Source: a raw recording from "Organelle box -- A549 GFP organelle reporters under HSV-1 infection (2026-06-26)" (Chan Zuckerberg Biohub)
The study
Live A549 human lung adenocarcinoma cells, each well carrying one GFP-tagged organelle marker, are left uninfected or given mCherry-tagged herpes simplex virus 1 (HSV-1) at MOI 3 and imaged on a spinning-disk confocal every 3 hours.

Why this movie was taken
It is one of 32 infected fields (wells B3, C3) filmed with this marker, beside 9 uninfected fields (well A3); nobody chose it for what it shows. It is from well C3. Top left: GFP-tagged SLC3A2, a plasma membrane marker, as a maximum projection that may not span the whole cell depth. Top right: label-free phase, one plane. Bottom left: the virus's mCherry, which fills infected cells, one plane. Bottom right: Hoechst (DNA), one plane. There are 7 frames, at 0, 3, 6, 9, 12, 15 and 18 h after virus was added; 0.352 µm per pixel. Cells can move, divide or detach unseen between frames. Fluorescence is reduced in size, with gamma 0.7 and fixed contrast; the brightest parts can saturate. Bleaching, drift and focus are not corrected. Fields of one well may overlap and are not independent replicates.

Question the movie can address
Do the plasma membrane marker, cell shape, nuclei and viral mCherry signal change over 18 h after virus is added, and if so, when and in which cells?

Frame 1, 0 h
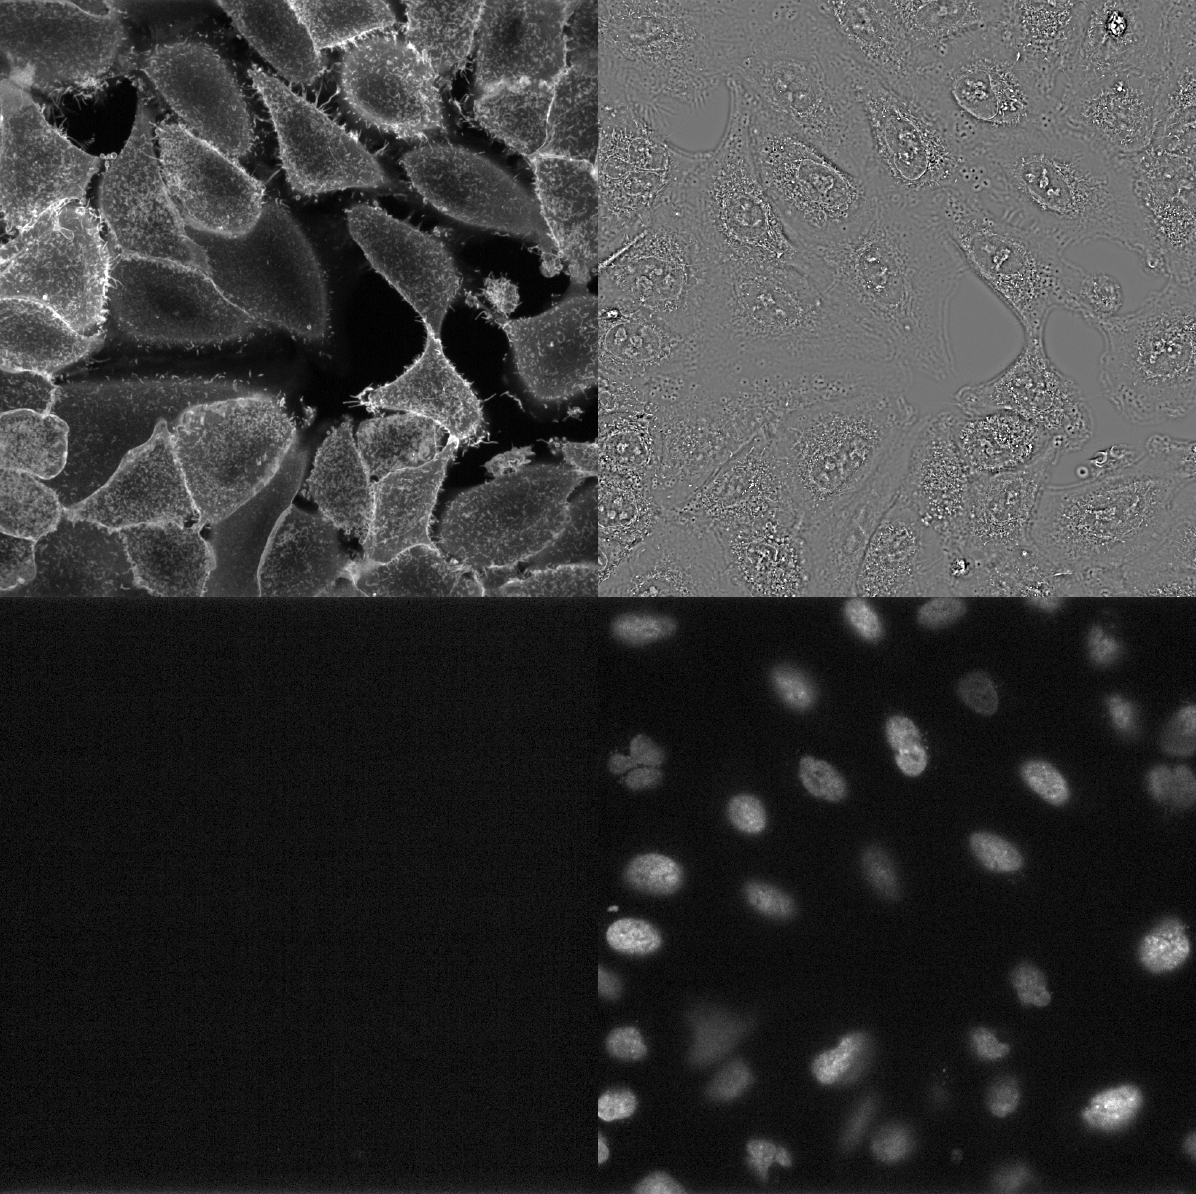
These A549 cells form a nearly confluent epithelial sheet in which GFP-tagged SLC3A2 outlines the cell surface. SLC3A2 (CD98 heavy chain) is known to carry amino acid transporters such as SLC7A5 to the plasma membrane and to bind β-integrins, so it links nutrient uptake to adhesion. HSV-1 normally fuses with a cell membrane, sends its capsid to a nuclear pore and replicates its DNA in the nucleus. It later fills the membranes with viral glycoproteins and disrupts the cytoskeleton. The experiment asks whether the surface, cell shape and nuclei change as viral mCherry appears; at MOI 3, about 95% of cells should in theory receive at least one infectious particle.

At 0 h the cells look uninfected. No mCherry rises above background, as expected before viral genes are expressed. SLC3A2 covers short surface projections, probably microvilli, and marks fine fibres at free edges and bright seams where neighbours' membranes meet. Its level varies between cells, probably through unequal expression and cell height. The cells are spread and polygonal or elongated, with a few gaps between them. Most nuclei are smooth ovals with textured chromatin, but several are already lobed, including a three-lobed one, so lobing alone cannot later be blamed on the virus.

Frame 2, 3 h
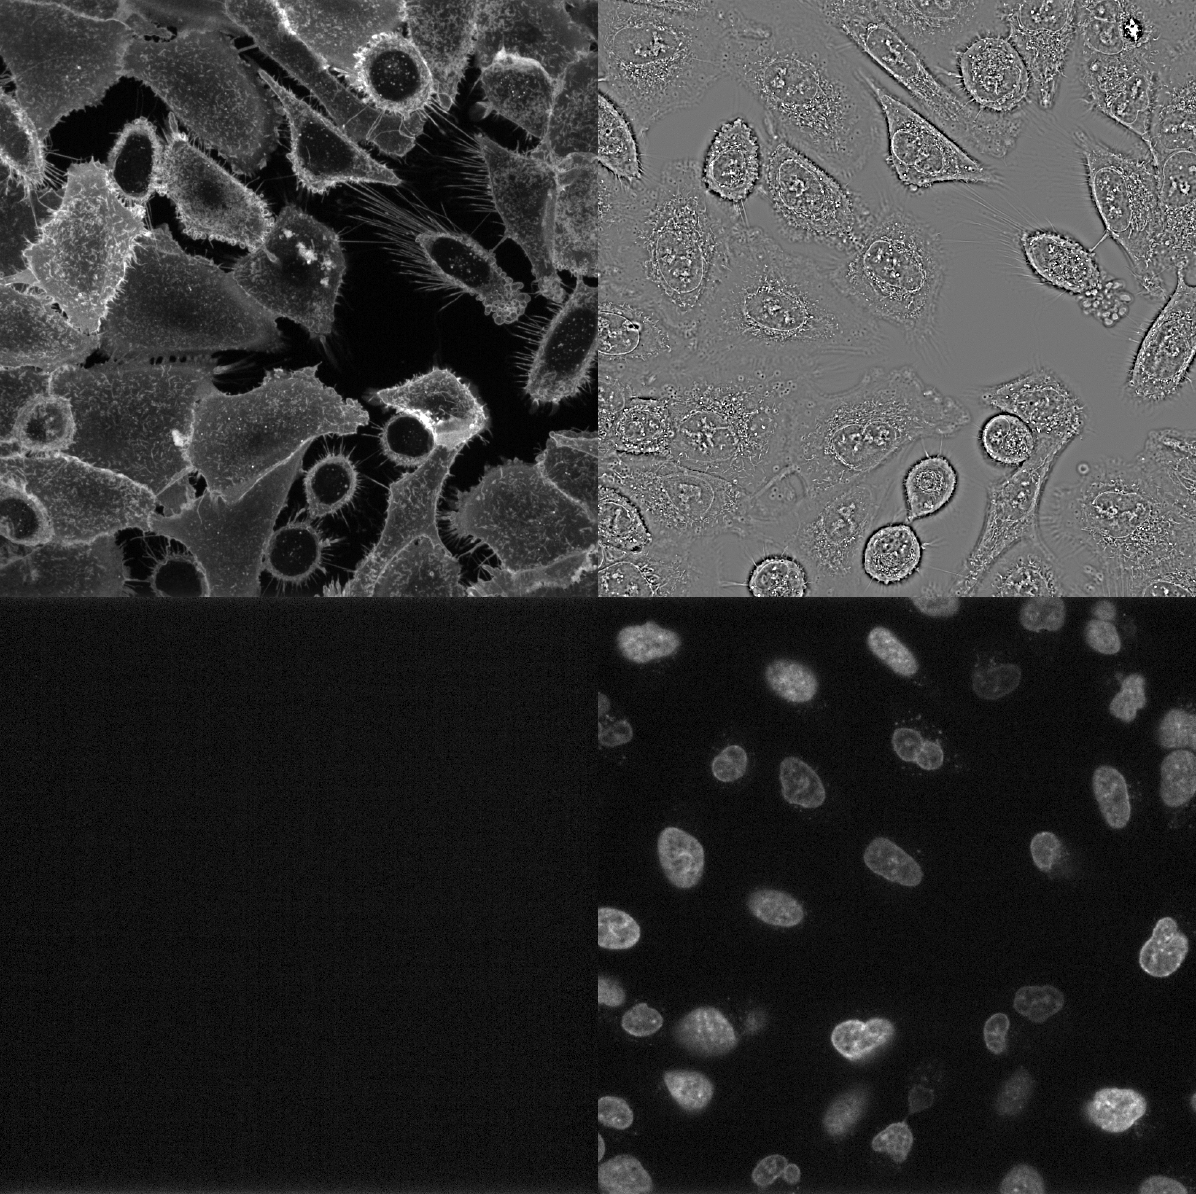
A subset of the A549 cells has lost its spread shape, while many neighbours remain flat. The cells beside the central gap have pulled in, leaving long SLC3A2-lined fibres that point toward ground they probably occupied before. These are retraction fibres: membrane tethers held by adhesions that persist as the cell body contracts. Several other cells are now round or oval with short spikes, and gaps have widened. Their nuclei lack condensed mitotic chromosomes, so mitotic rounding does not explain most of them.

Early HSV-1 proteins can loosen adhesion and the cytoskeleton, but no cell shows mCherry yet. Early infection below the reporter's detection is therefore likely. In two uninfected fields imaged the same way, the cells spread further over this interval, from about 63% to 72% of the field, while this sheet fell from 90% to 84%. Imaging alone therefore does not cause the contraction, although a reaction to the inoculum itself remains possible. The dark centres of rounded cells probably reflect tops lying above the projected depth, not SLC3A2 loss. Nuclei look crisper, with brighter edges; equally sharp uninfected nuclei look similar, so focus alone could explain it.

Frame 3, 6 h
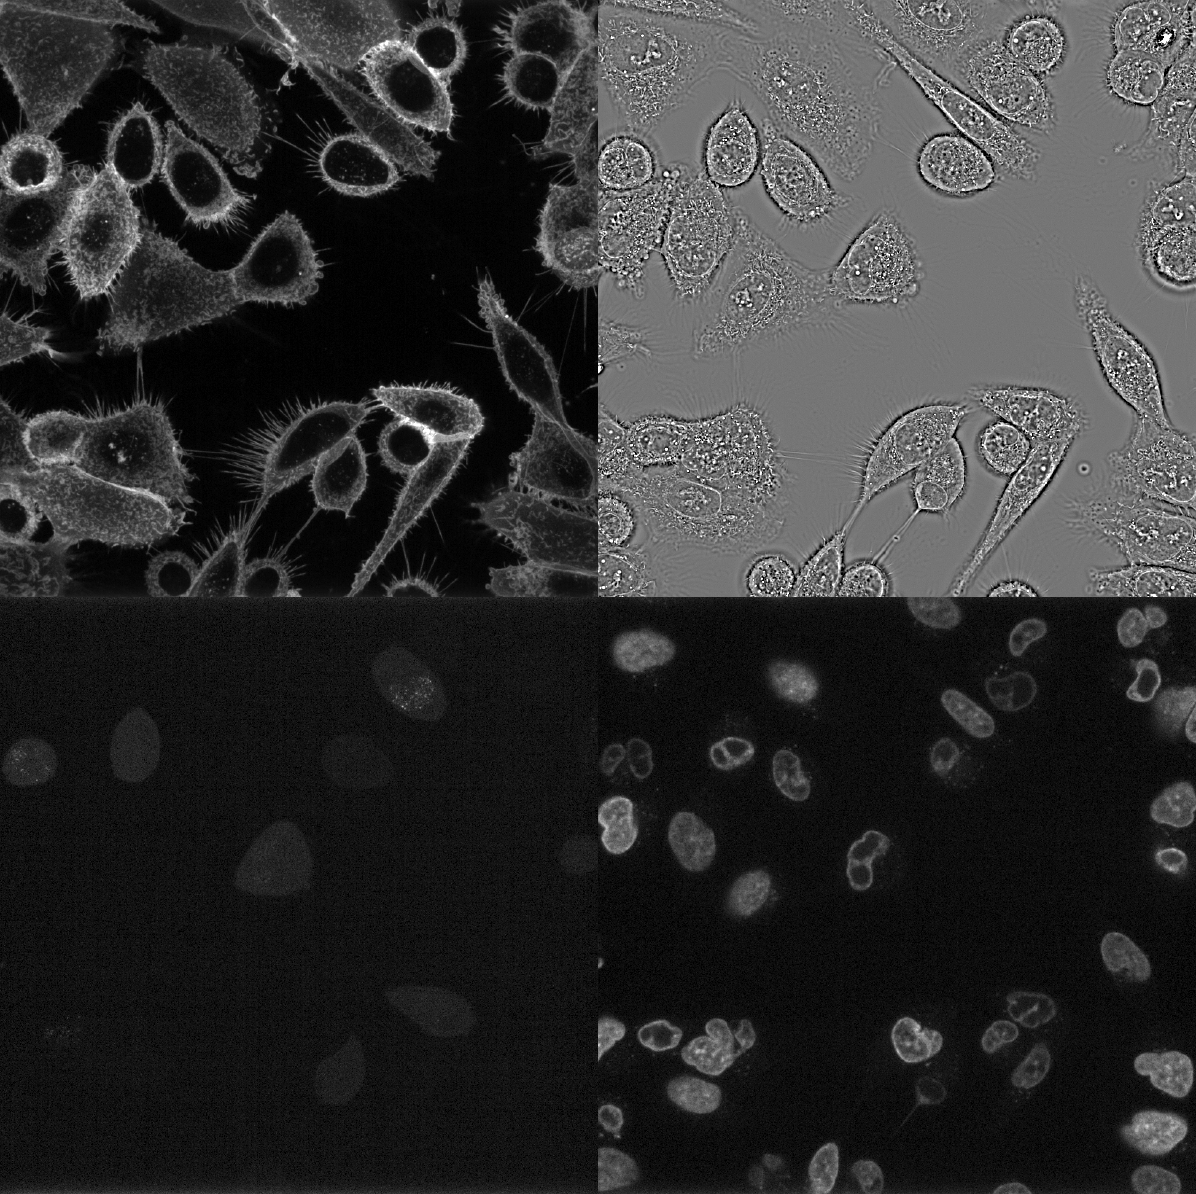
Viral gene expression has become detectable: about eight A549 cells now carry faint, cell-filling mCherry. Most have contracted bodies, and one was already oval at 3 h. That fits the idea that shape change can precede a visible reporter, though several rounded or retracting cells still show no mCherry, so undetected infection and a reaction to the inoculum both remain possible. In one upper cell, fine puncta lie within the nuclear outline, suggesting early assembly or aggregation of the reporter rather than scattered autofluorescence.

The nuclei give stronger evidence of lytic infection. In most mCherry-positive cells, Hoechst now outlines a rim, sometimes with a band across, around a dim interior. HSV-1 replication compartments are known to push host chromatin to the nuclear edge (PMC6832731), so viral DNA replication is the probable cause. Some mCherry-negative cells have similar nuclei, but uninfected fields show almost none.

Retraction has spread across the sheet: SLC3A2-covered area has fallen from 84% to 57% of the field in 3 h, leaving labelled fibres at cell edges, while uninfected sheets keep expanding. SLC3A2 still outlines every cell but is dimmer within it; rounding could cause part of this, because tall cells rise out of the projected depth.

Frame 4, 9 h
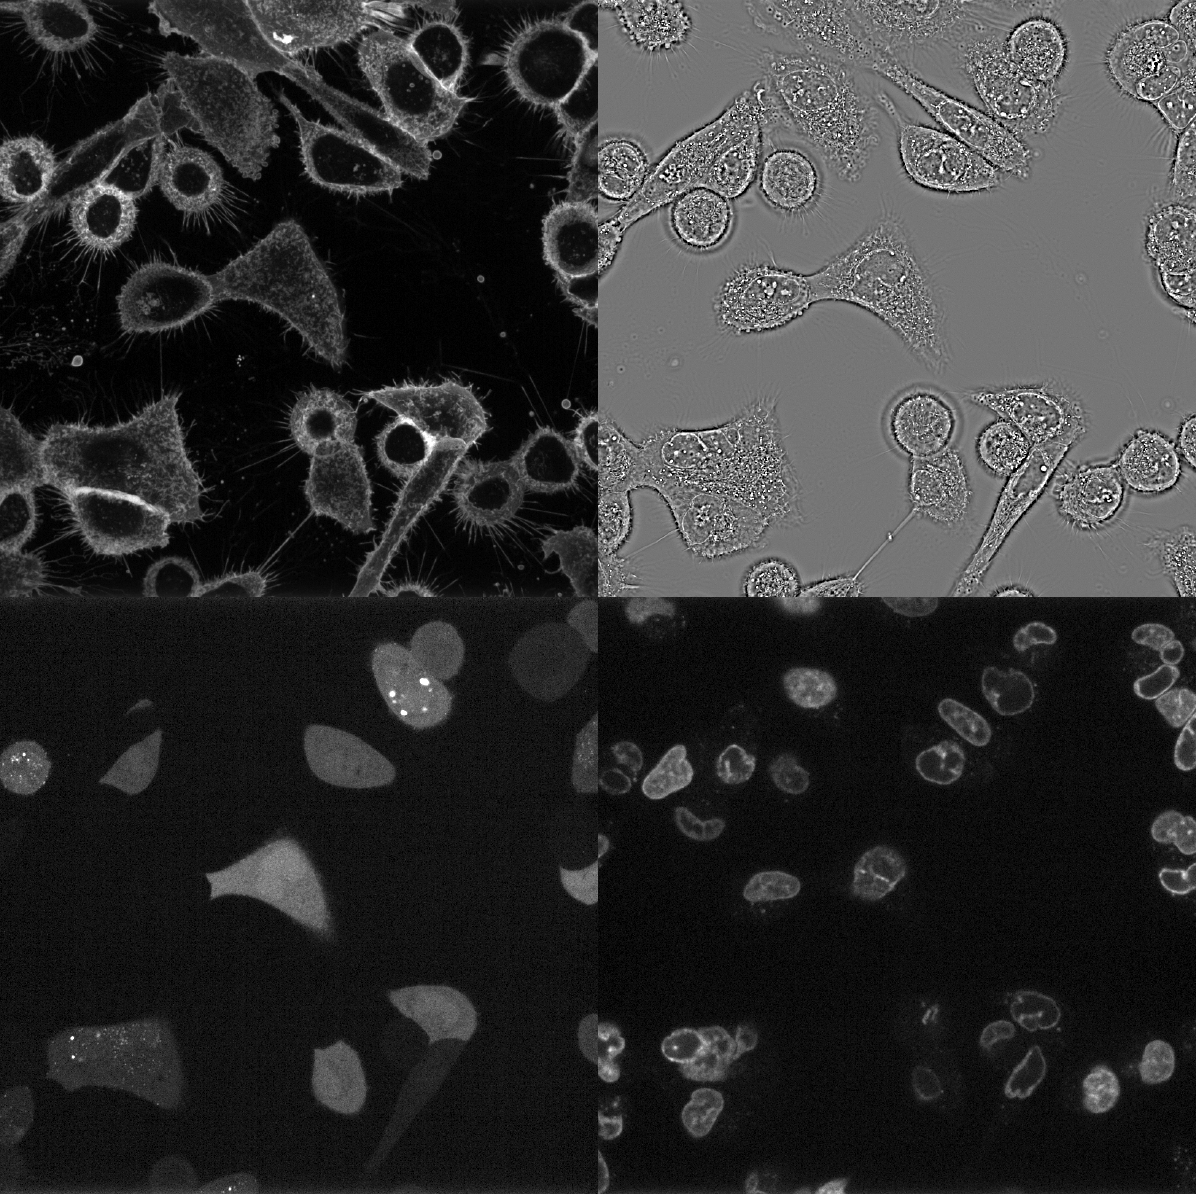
Two infected cells have probably fused. At 6 h a rounded cell with its own SLC3A2 border and mCherry puncta over a hollow nucleus sat against the flat lower-left cell. That border is now gone, one even mCherry signal spans both territories, and the hollow nucleus lies beside the flat cell's lobed nucleus. HSV-1 gB, gD and gH/gL at the surface can fuse neighbouring membranes; overlap would have left a border. A second neighbour remains separate behind a bright SLC3A2 seam.

Viral expression is also rising and spreading: mCherry has brightened in most cells positive at 6 h, and about twice as many are now positive. Late starters may have met fewer virions, entered infection later or received virus from neighbours.

Contraction is not a one-way consequence of expression. The central mCherry-positive cell has re-spread into a broad triangle while its nucleus enlarged around a dim interior. Its neighbour has meanwhile contracted and still lacks mCherry, as do several newly rounded cells. Early cytoskeletal loosening followed by partial re-adhesion would fit.

In one upper cell, fine nuclear puncta have given way to a few bright bodies near the Hoechst rim, suggesting reporter aggregation or assembly. SLC3A2 still coats cell surfaces, and retracting cells have left labelled fibres and fragments on the substrate.

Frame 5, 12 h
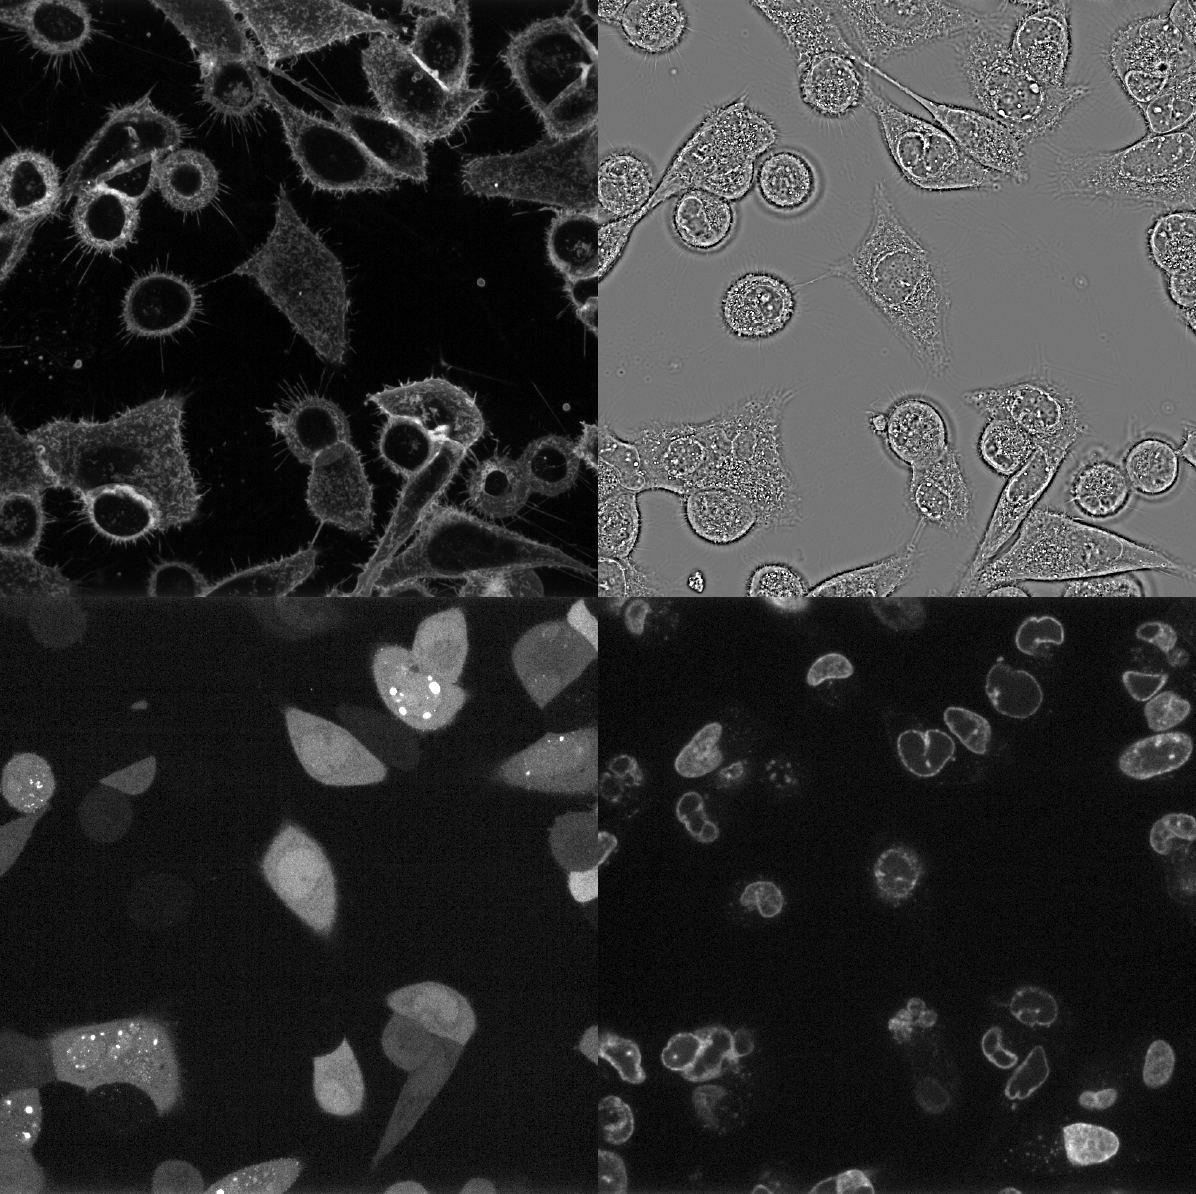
Several A549 cells that contracted before any clear reporter signal are now beginning to show viral expression. The central cell's former partner has rounded, keeping only a thin membrane tether, and is faintly mCherry-positive. A rounded cell in the upper-left cluster has also turned positive while its nucleus hollowed into lobes. This strengthens the case that shape change can precede detectable reporter, although other newly rounded cells remain negative.

Expression keeps rising in most established cells. The central cell stays spread, with mCherry brightest over its nucleus, and bright bodies have multiplied in the flat, probably fused lower-left cell. One early positive cell in the upper-left cluster is an exception: its mCherry has not risen since 9 h, and less of it shows as neighbours crowd over it. More nuclei are thin Hoechst rims around dim interiors, consistent with expanding replication compartments. Two rounded, mCherry-negative cells show scattered or clumped Hoechst, which could be mitotic chromosomes, a multilobed nucleus or nuclear breakdown.

SLC3A2 still coats the surface but is dimming, even in the central cell, which remains spread, so rounding is not the whole cause. Brighter patches over some cell bodies could be membrane folds or internalised marker; the projection cannot distinguish them.

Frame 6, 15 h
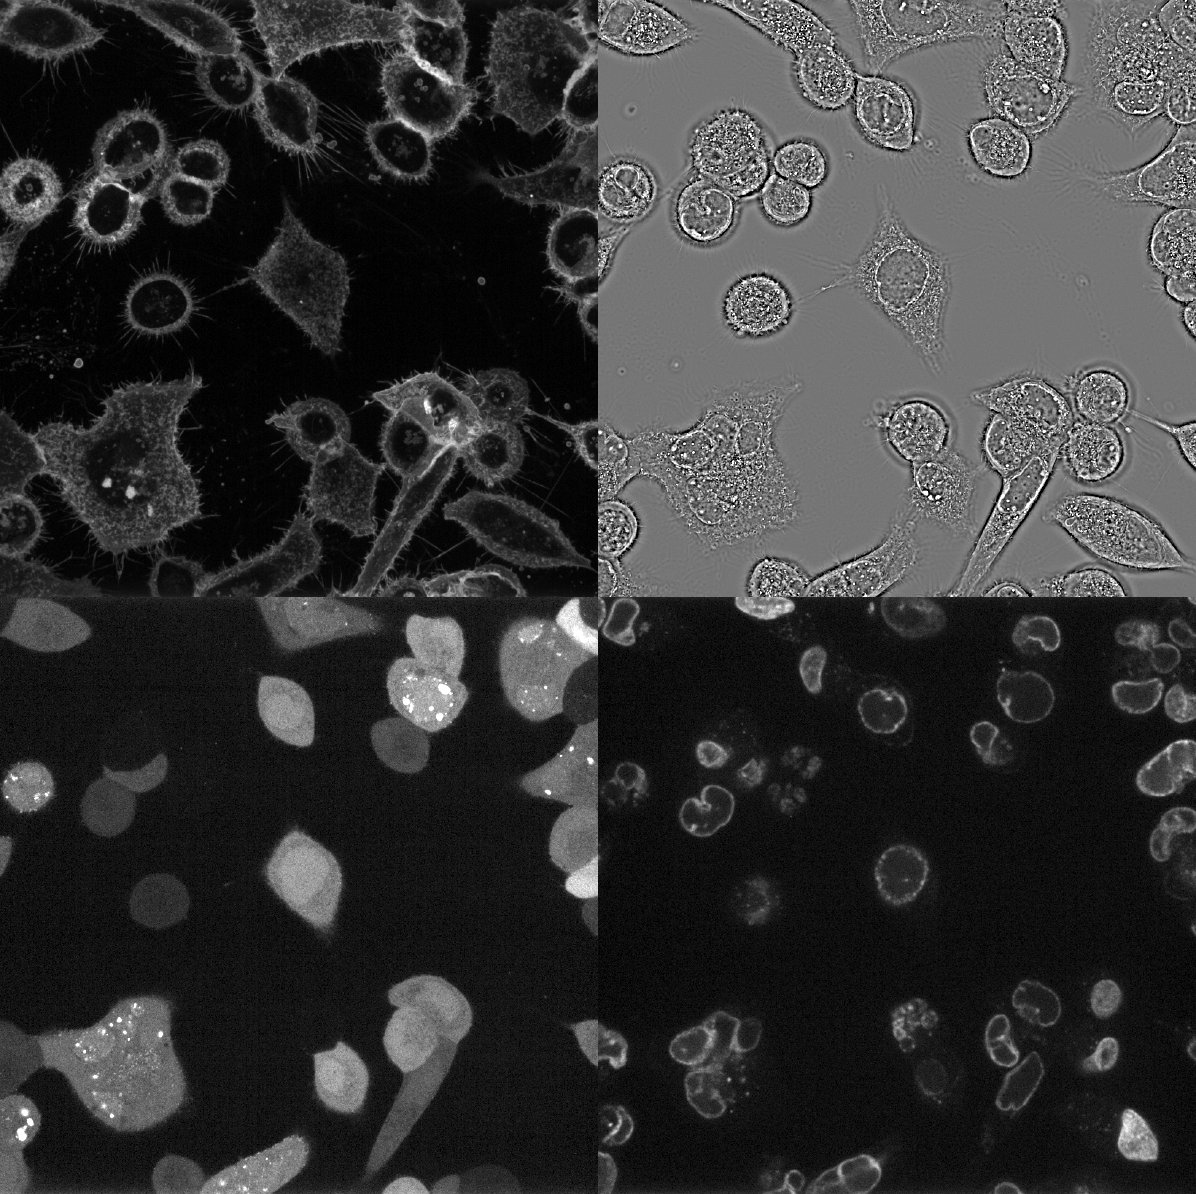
The lower-left fused cell has probably taken in another neighbour. At 12 h a rounded, mCherry-negative cell sat in a notch of this flat cell. Now its outline and SLC3A2 seam are gone, mCherry fills the notch evenly, and its nucleus, now a hollow rim, lies in the shared cytoplasm beside the others. The flat area has grown by almost half without a rise in its own mCherry, as expected if cytoplasm was shared; overlap or engulfment is less likely. HSV-1 glycoproteins at the surface can drive such fusion. Bright SLC3A2 bodies there may be membrane internalised from the lost boundary. In the lower cluster, the round cell now matches the cap-shaped cell in mCherry, through mixing or its own expression, while the elongated cell stays dimmer.

The central nucleus has become a large, mCherry-rich sphere with beaded peripheral Hoechst, consistent with advanced chromatin margination, and its rounded partner has brightened.

One rounded, mCherry-negative cell in the upper-left cluster has apparently divided into two smaller cells with clumped Hoechst, so its scattered DNA at 12 h was probably mitotic or multilobed rather than breaking down.

